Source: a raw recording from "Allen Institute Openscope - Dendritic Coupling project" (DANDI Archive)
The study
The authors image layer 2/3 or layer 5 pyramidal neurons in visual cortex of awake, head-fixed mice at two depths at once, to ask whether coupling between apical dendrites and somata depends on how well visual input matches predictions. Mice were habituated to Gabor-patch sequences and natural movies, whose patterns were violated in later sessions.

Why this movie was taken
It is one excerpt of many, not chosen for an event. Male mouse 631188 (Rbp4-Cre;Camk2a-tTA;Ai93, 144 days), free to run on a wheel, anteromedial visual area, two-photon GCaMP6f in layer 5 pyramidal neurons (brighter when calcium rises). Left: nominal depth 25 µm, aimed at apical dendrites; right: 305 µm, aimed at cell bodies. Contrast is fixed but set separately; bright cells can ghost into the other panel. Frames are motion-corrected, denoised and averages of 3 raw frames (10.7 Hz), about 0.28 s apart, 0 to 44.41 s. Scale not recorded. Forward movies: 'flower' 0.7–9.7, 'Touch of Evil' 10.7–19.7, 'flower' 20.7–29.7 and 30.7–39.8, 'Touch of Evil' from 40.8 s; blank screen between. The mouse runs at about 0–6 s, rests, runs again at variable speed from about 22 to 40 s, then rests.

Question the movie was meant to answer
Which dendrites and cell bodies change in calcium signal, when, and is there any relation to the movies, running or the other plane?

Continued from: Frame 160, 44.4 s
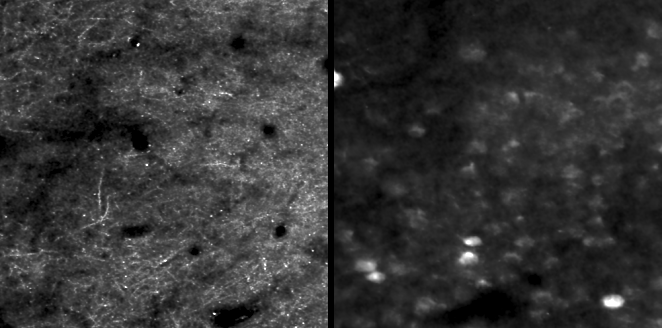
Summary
Layer 5 pyramidal neurons join two compartments: deep somata and apical tufts in layer 1, known to receive top-down input. GCaMP6f reports calcium from spikes and dendritic events. Throughout the movie somata fired in relays, mostly brightening abruptly and fading over about a second or more, with occasional loose groups (2.5, 11.2, 31.3, 41.6 s). During the first run (0–6 s) the long layer 1 dendrites stayed steady and a few short processes lit at 5.0–5.3 s. At rest, small tuft events appeared (8.9, 12.8, 14.2, 19.6 s). From the start of the second run they became frequent: six or more processes at 24.0 s, a long dendrite at 26.3–26.5 s, and broad sets at 27.4–27.7, 31.3, 37.1, 38.3 and 39.1 s, with one set replacing another within about half a second. Tufts quieted by 39.7 s while some somata kept firing; branches lit again at 40.5 s. Tuft signals usually faded within half a second, faster than somata.

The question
Partly. Somata are tied to the movies: their pattern of firing correlates between showings at matched times (0.37 for 'Touch of Evil', at rest both times; 0.30, 0.20 and a weak 0.12 for 'flower'), not with shifts beyond about 2 s and not between movies (−0.03). Layer 1 processes as a group show no such repeat, though most lit only once. Tuft events clustered in the second run, but one of the broadest came when the mouse had slowed to about 3 cm/s, and running is neither sufficient (0–6 s) nor required. Between planes, the best match is a soma beside the large vessel with three processes, together at both 14.2 and 37.1 s. Many somatic bursts lacked a visible tuft event, and the reverse, but unimaged branches prevent any firm conclusion about uncoupling.

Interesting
1. A ring-shaped soma lit with the same layer 1 processes at 32.4 and 38.3 s, but not in its smaller bouts at 11.5, 41.6 and 42.5 s. If it is one cell, only large bursts reach the tuft. In mouse V1, many somatic events fade on the way to the tuft, and in slices distal dendrites respond reliably only above about 50 Hz (PMC6974354). The large bouts also came during running and 'flower', so size and state are confounded. Test: sparse labelling with soma, trunk and tuft imaged together, sorted by burst size and running.

2. Three somata and a branched process answered 'flower' onset at 1.1–1.4 and 31.3 s, while the mouse ran, but not at 20.7 s, at rest; other cells answered 'Touch of Evil' at rest. The pattern is clear, but three trials cannot prove gating by running. Test: many repeated onsets, sorted by running and pupil size.

3. A soma at the field's lower edge flashed just after all four movie endings, for both movies, with or without running. It may signal the change to blank; it also flashed once at 0.6 s on the blank screen, and it is cut by the border. Test: truncate or extend the clips and vary the blank's luminance.

